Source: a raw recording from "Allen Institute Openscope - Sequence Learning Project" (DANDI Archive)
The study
Head-fixed mice on a running wheel passively watch three 2 s greyscale natural movie clips (A, B, C) while a multi-plane two-photon microscope images four visual cortical areas at two depths each. Random-order sessions come before and after training on the fixed sequence A-B-C. The study asks whether cortical neurons come to predict a learned sequence, and whether this is common to several areas.

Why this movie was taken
It is one excerpt of many, not chosen for what it shows, from a training session (repeats 113-123 of 500; one earlier training session on record). Awake female mouse 703102, Cux2-CreERT2;Camk2a-tTA;Ai93(TITL-GCaMP6f), anteromedial visual cortex (AM), 267 µm deep. GCaMP6f in upper-layer excitatory neurons brightens when a cell fires. Left: fluorescence, fixed contrast. Right: same field as dF/F against each pixel's median in this clip, 0% black to +76% white, so steady brightness is removed; flickering speckle is noise. It lasts 59.32 s, 142 frames about 0.42 s apart, each averaging 4 raw frames; smoothed, motion-corrected by the authors, bleaching uncorrected. Pixels 1.2 µm. Clips run back to back: C at 0.8 s, A 2.8, B 4.8, and so on every 2 s. Mean running speed per 3 s bin ranges from 1 (36-39 s) to 45 cm/s.

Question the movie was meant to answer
Which cells in this field change in brightness, when, and is there any relation to the clips or to running?

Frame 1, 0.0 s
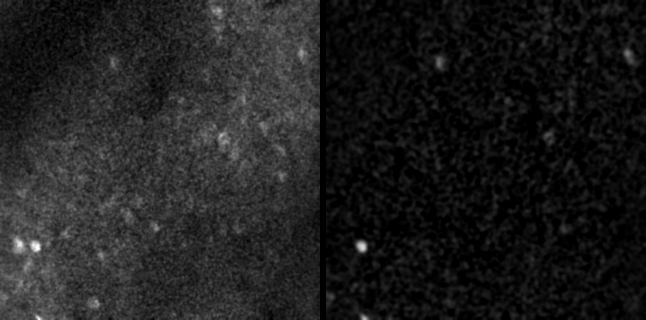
This field holds upper-layer excitatory neurons of AM, a higher visual area that receives input from primary visual cortex and exchanges signals with other cortical areas and the thalamus. When one of these neurons fires, calcium enters through voltage-gated channels and binds GCaMP6f. The soma brightens within tens of milliseconds, then fades over several hundred as calcium is pumped out, so each frame reports recent firing rather than single spikes. In other work, activity in mouse visual cortex depends on both the image and running. The test here is whether any cell fires at a consistent point in the A-B-C cycle, follows running, or does neither.

Clip B is on now, and activity is sparse. One soma of a closely spaced pair is well above its own median, while its neighbour, almost as bright in raw fluorescence, hardly registers in dF/F: it is probably steadily bright, from high resting calcium or strong expression. Two isolated cells and one cut by the field edge are also elevated, and a ring-shaped soma, its nucleus probably free of indicator, is weakly so. Most of the tissue is dim neuropil and quiet cells, with dark zones that are probably vessel shadows. These cells may have begun firing before the recording, so one frame cannot tie them to B.

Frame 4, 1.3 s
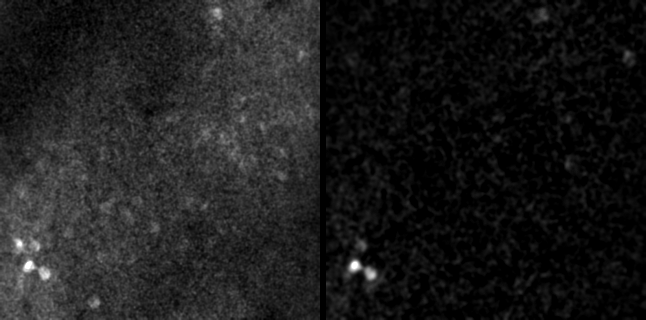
Active neurons hand over within about a second, as expected if each fires in brief bursts. The bright member of the original pair loses most of its dF/F by 0.4 s and is faint by 0.8 s, so its firing had largely stopped and calcium was being cleared. The isolated upper cell and the edge-cut cell also fade by 0.4 s. Late in clip B, the ring-shaped soma brightens briefly at 0.4 s, while the cell near the far edge is high at 0.4 and 0.8 s before dimming.

Two neurons beside the original pair, quiet through 0.8 s, are then strongly bright at 1.3 s. All four somata are visible in raw fluorescence, so this is new firing, not tissue movement. Both start within half a second of clip C's onset, consistent with shared visual input, but running, local recurrent drive or coincidence could also explain one joint event. If C drives them, they should fire again near 7.3 s.

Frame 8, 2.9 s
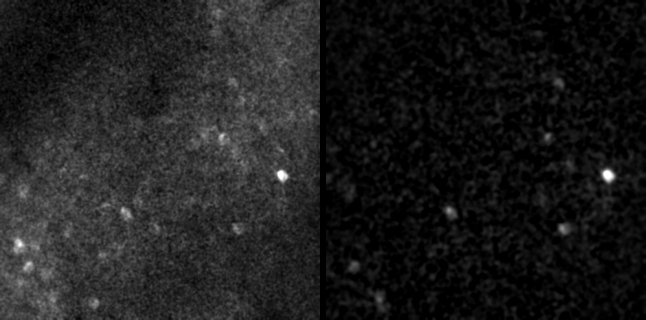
The population hands over again: the two neurons that fired early in clip C fall silent, and a different, scattered set becomes active around the C-to-A change. One of the earlier pair is almost gone by 2.1 s, while its partner keeps a weak signal to 2.9 s. Both therefore gave a brief burst followed by calcium clearance, the partner probably with a few more spikes.

At 2.9 s, just after A starts, a different soma near the far edge jumps from dim to the brightest in the field within one frame, probably a burst of several spikes. Another cell, in mid-field, also rises here, and the ring-shaped soma is slightly up. Two others were already weakly elevated at 2.5 s, so A's onset cannot have started their rise; late C, running or learned anticipation remain possible.

The background also dips late in C and recovers at 2.9 s. It changes almost as much in the darkest tissue as in the brightest, so it is probably stray light from the stimulus screen and not shared neuropil activity. If A drives the brightest cell, it should fire again near 8.9 s.

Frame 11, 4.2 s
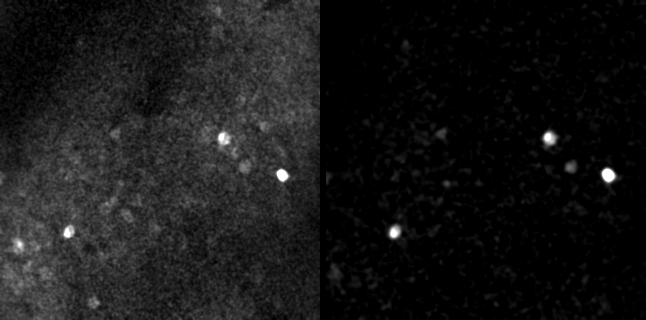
Different AM neurons fire at different times through clip A. The cell near the far edge stays at display maximum from 2.9 to 4.2 s, longer than one brief burst should last, so it probably keeps spiking, although saturation could hide a slow decay. At 3.4 s a thin, curved process below it brightens briefly, perhaps its dendrite filling with calcium as spikes travel back from the soma.

An intermediate cell, lying between it and the ring-shaped soma, brightens at 3.4 s, is still bright at 3.8 s and fades by 4.2 s. The ring-shaped soma itself, only weakly active before, jumps at 3.8 s and stays bright. A distant, previously quiet cell follows at 4.2 s. The cells that were weakly active around the C-to-A change have faded by 3.8 s. The background is lower than at 2.9 s, so these are individual responses and not a shared rise.

The staggered onsets would fit neurons tuned to different moments of A, but running or chance remains possible. If A drives them, they should fire in the same order near 8.9, 9.4, 9.8 and 10.2 s.

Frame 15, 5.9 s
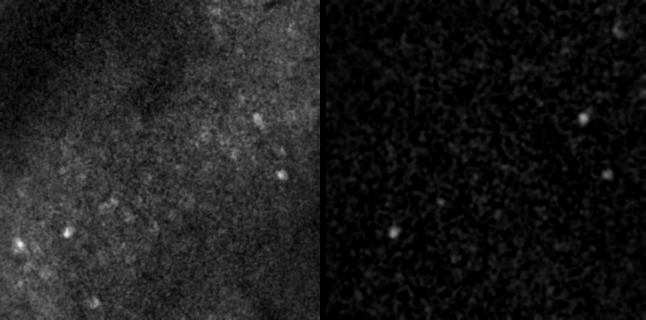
The cells that carried clip A wind down as a new set fires briefly around the start of B at 4.8 s. The near-edge cell shrinks slightly at 4.6 s, then dims steadily until it is faint at 5.9 s, so its spiking probably tapered off late in A and a large calcium load was then cleared. The ring-shaped cell fades faster, mostly gone by 5.0 s. The distant cell instead reaches display maximum at 4.6 and 5.0 s, straddling the clip change, before it too decays.

Four somata stand out at 5.0 s, but one had begun to rise at 4.6 s, before B, so B's onset cannot explain them all. One of the other three peaks only at 5.5 s, while its companions fade. At 5.9 s an isolated soma above the near-edge cell lights up alone.

This fits sparse firing at different moments of the clips, but running remains possible. Clip-driven cells should repeat near 11.0, 11.5 and 11.9 s.

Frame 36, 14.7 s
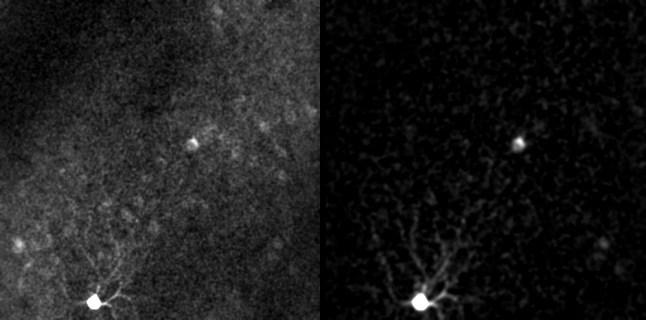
Late in clip C, one neuron fires so strongly that calcium fills its dendrites as well as its soma. It was an ordinary, modestly bright cell until 13.9 s; by 14.3 s it saturates, with branching processes lit around it, still lit at 14.7 s. A high-frequency burst probably did this, spikes travelling back into the branches and opening calcium channels there; a dendritic calcium spike may have added to it. Its neighbours stay quiet, so this is not a field-wide discharge. It was not bright at the matching phase, 8.4-8.8 s, so C alone does not explain it. At 11.4 s another branching tree, with arms over 100 µm long, lit up briefly around a dim patch beside the dark zone; its soma probably lies mostly outside the plane.

Part of the A set repeats. The ring-shaped soma fires again at 9.3-9.7 s and the intermediate cell at 9.7 s, but the near-edge and distant cells stay dark. A new partner, about 35 µm from the ring-shaped soma, is bright at 8.8 s and again at 14.7 s, as A begins.

The early-C pair fires again near 7.3 s, one cell more weakly, but not at 13.5 s. The edge-cut cell of 0.0 s recurs late in B, at 6.7 and 12.6 s. A soma at the upper edge fires early in B, at 10.9-12.2 s.

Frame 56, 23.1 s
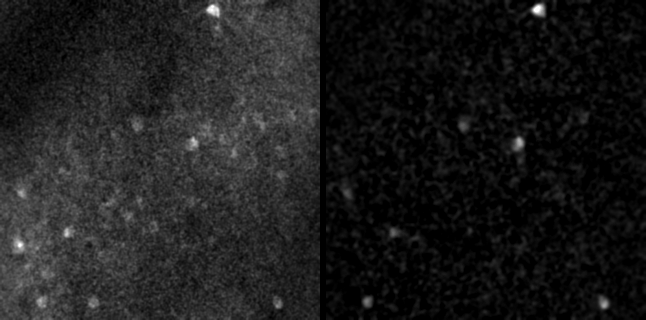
The neuron that filled its dendrites with calcium recovers slowly and does not discharge that way again at the next comparable phase, near 20.7 s. Its branches have largely faded by 15.6 s and are dark by 16.4 s, but its soma is still bright at 18.5 s and faint at 20.2 s. That is too long for GCaMP6f to report one burst, so it probably kept spiking, perhaps with a large calcium load to clear. Thin dendrites usually clear faster because of their high surface-to-volume ratio.

Clip A brings back the ring-shaped neuron twice: it saturates at 15.1 s and fires less strongly at 21.0-21.9 s, so it has now fired in all four A clips. By 16.0 s the brightest point has moved about 6 µm while nearby cells stay in place, so an abutting neighbour probably fires just after it. The intermediate cell also follows, at 15.6 s, but hardly responds in the A at 20.8 s. The partner that fired at 8.8 and 14.7 s is only weak at 21.0 s and bright at 23.1 s, so its phase preference is looser.

The upper-edge soma is strong at 17.2 s, weak or dark through C and A, and strong again at 23.1 s. With 10.9 s, that makes three successive B clips, each early in the clip; a fourth near 29.1 s would help.

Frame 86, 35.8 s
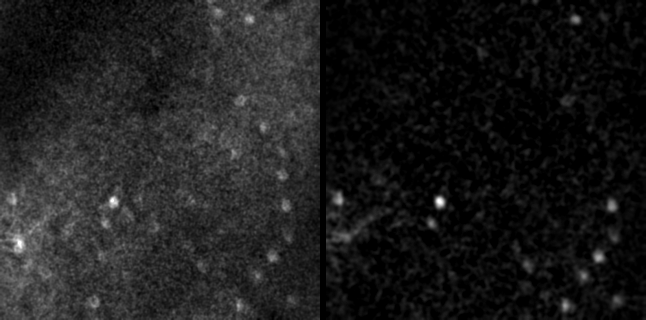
Clip A now draws its neurons out one after another. At 26.9 s the partner saturates; the ring-shaped soma peaks at 27.3 s, the intermediate cell at 27.8 s and the near-edge cell at 28.2 s, a sequence that fits neurons tuned to successive moments of A. At the next A the partner is only moderate (32.0-32.8 s), the intermediate cell again peaks around 33.7 s, and the ring-shaped and near-edge cells saturate there together.

The upper-edge soma misses B at 28.8 and 34.8 s. The cell that fires strongly there at 30.3-32.4 s, when little else is active, is centred about 6 µm away and is a different, abutting neuron. Early in C, one of the early-C pair fires alone at 25.2 s. The steadily bright cell saturates at 29.0 s, early in B, with a short process lit.

Two nearby cells alternate. One saturates as A starts, and by 34.9 s it is quiet while its neighbour saturates. At 35.8 s the first fires again as the neighbour fades, so proximity does not mean shared firing.

By 35.8 s, a second into B, a scattered group of modestly active somata appears. They were mostly quiet at 29.9 s, nearly the same phase, so B alone cannot account for them. The mouse is slowing, averaging 9 cm/s, so a running change is possible. Dendrite-like processes beside the steadily bright cell also light up, probably with calcium from its own spikes.

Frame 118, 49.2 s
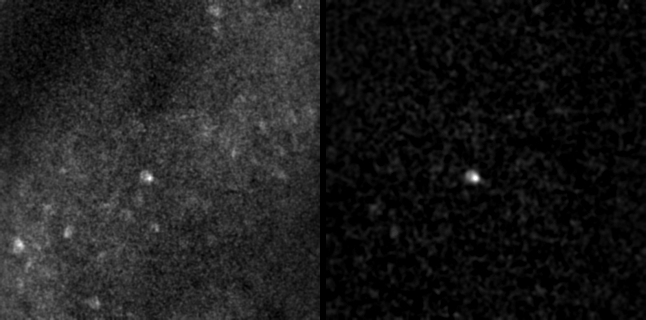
As the mouse almost stops and then speeds up, AM's response to clip A splits. At the A starting at 38.8 s, after a mean of 1 cm/s, the near-edge cell saturates from 39.1 to 41.2 s and the intermediate cell is strong, yet the ring-shaped soma and its partner, reliable until now, stay silent. At the A of 44.8 s, with the mouse running at about 30 cm/s, the reverse happens: the partner saturates at 45.0 s and the ring-shaped soma at 45.4 s, while the near-edge and intermediate cells are dark. Visual signals from A therefore reached AM in both cycles; running or arousal may select which cells answer, though two cycles cannot show that.

Another soma saturates at 44.6 s, just before A, so A's onset cannot have triggered it. A lower soma stays bright from 45.4 to 46.3 s and probably keeps spiking.

The upper-edge soma returns early in B, briefly at 41.2 s and more strongly from 47.1 to 48.0 s, after missing the two previous B clips. Its early-B preference survives but is not perfectly reliable.

The group seen at 35.8 s is absent at 48.0 s, at nearly the same phase, further weakening a B explanation. A few weakly active cells fire through the slow C clip at 36.8-38.8 s, and the field is almost quiet at 43.3 s. The lone cell firing early in C at 49.2 s was silent at 43.3 s.

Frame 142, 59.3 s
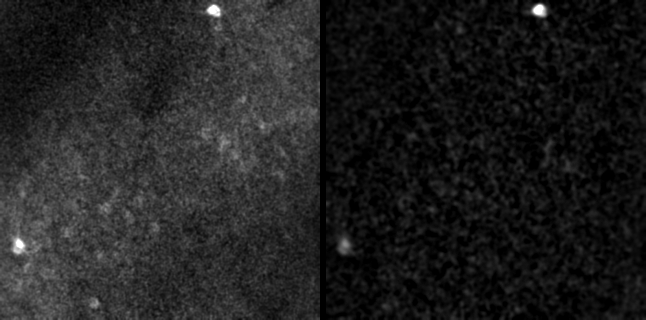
With the mouse running at over 40 cm/s, the sequence-locked neurons repeat cleanly. At the A of 50.8 s the partner is bright at 50.9 s and the ring-shaped soma at 51.3-51.7 s; at the A of 56.8 s the partner is bright at 56.8-57.2 s and the ring-shaped soma saturates at 57.2 s. By 58.1 s the signal there has moved about 6 µm while the partner stays in place, so an abutting neighbour has taken over, as at 16.0 s. The near-edge cell is silent in both A clips and the intermediate cell fires only weakly in the second.

The upper-edge neuron saturates at 53.4 and 59.3 s, 0.5-0.6 s into B, extending its run to four consecutive cycles from 41.2 s. Another soma, cut by the same edge, fires just before it at 52.2-52.6 s, late in A. Running would have to recur every 6 s to explain such timing, so clip content or clip changes probably drive it. A fixed order cannot separate stimulus response from learned prediction.

A soma that fired with the partner's first burst, at 8.4 s, saturates again at 50.5 s, just before A. The lone early-C neuron of 49.2 s fires again at 55.1 s, a little more weakly, alongside the distant cell of 4.2 s, which began rising around the B-to-C change. The steadily bright cell rises at 58.9-59.3 s, early in B as at 29.0 s, but not at 53.4 s, so B alone does not explain it.

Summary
Upper-layer AM neurons combine input from primary visual cortex with local and long-range signals, and when one fires, calcium entry brightens its GCaMP6f. Activity here stayed sparse: a few somata were bright at once, usually for 1-2 s, and the active set kept changing. Many cells fired with no consistent place in the cycle, but a small set did.

Four neighbouring cells favoured A. The ring-shaped soma fired in nine of ten A clips, its partner around most A onsets, the intermediate cell in six clearly and one weakly, and the near-edge cell in five. The upper-edge neuron fired early in B at 10.9, 17.2, 23.1, 41.2, 47.1, 53.4 and 59.3 s, missing three B clips; the late-B signal near 31 s came from an abutting cell. Weaker candidates are a soma cut by the upper edge, late in A, and the edge-cut cell of 0.0 s, late in B.

Calcium filled dendrites at 11.4 and 14.3 s, with smaller processes at 29.0 and 35.3 s. No field-wide neuronal discharge appeared; the background flicker is probably stray screen light.

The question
Largely answered for the clips. The ring-shaped neuron is clearly locked to the sequence: it is first bright at 3.8, 9.3, 15.1, 21.0, 26.9, 33.7, 45.0, 50.9 and 57.2 s. This recording cannot separate image response, clip change and prediction. In a later random-order recording of the same mouse, what is probably the same cell or its abutting neighbour responded in all seven A clips, whatever preceded them, and in no B, C or grey. That favours an image response.

Running is a candidate modifier. The near-edge cell was strong at every A with mean speed up to 25 cm/s and weak or silent above; the intermediate cell showed a similar trend and the upper-edge cell the opposite. With about ten cycles, 3 s speed averages and several cells tested, this is suggestive only. In other work, many AM neurons are less active during faster running under visual stimulation (PMC8967903).

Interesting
1. At 38.8 s the ring-shaped soma and its partner missed A while the near-edge and intermediate cells fired strongly. Complete loss of the stimulus, as by eye closure, is therefore unlikely; a small gaze shift, arousal or chance could spare some cells. Stillness alone is a poor explanation, because cells at this spot answered nearly every A in two recordings of this mouse standing still. The split is certain, its cause a guess. Comparing hundreds of repeats by speed, pupil and eye position would test it.

2. The discharge seen at 14.3 s left the soma bright at 18.5 s. It could be an intense burst with a dendritic calcium spike, perhaps able to trigger plasticity, or abnormal excitability. Epileptiform events occurred in one of seven mice of this genotype, but they span large cortical regions (PMC5604087), unlike this single cell. Faster dendritic imaging or patch recording, and a check for altered tuning afterwards, would help.

3. At 16.0 and 57.6-58.1 s an abutting soma fires just after the ring-shaped one while nearby cells stay in place, so tissue motion is unlikely. This may be a small local sequence, or two cells tuned to successive moments of A. Separating the somata in unaveraged frames would show how reliable the order is.

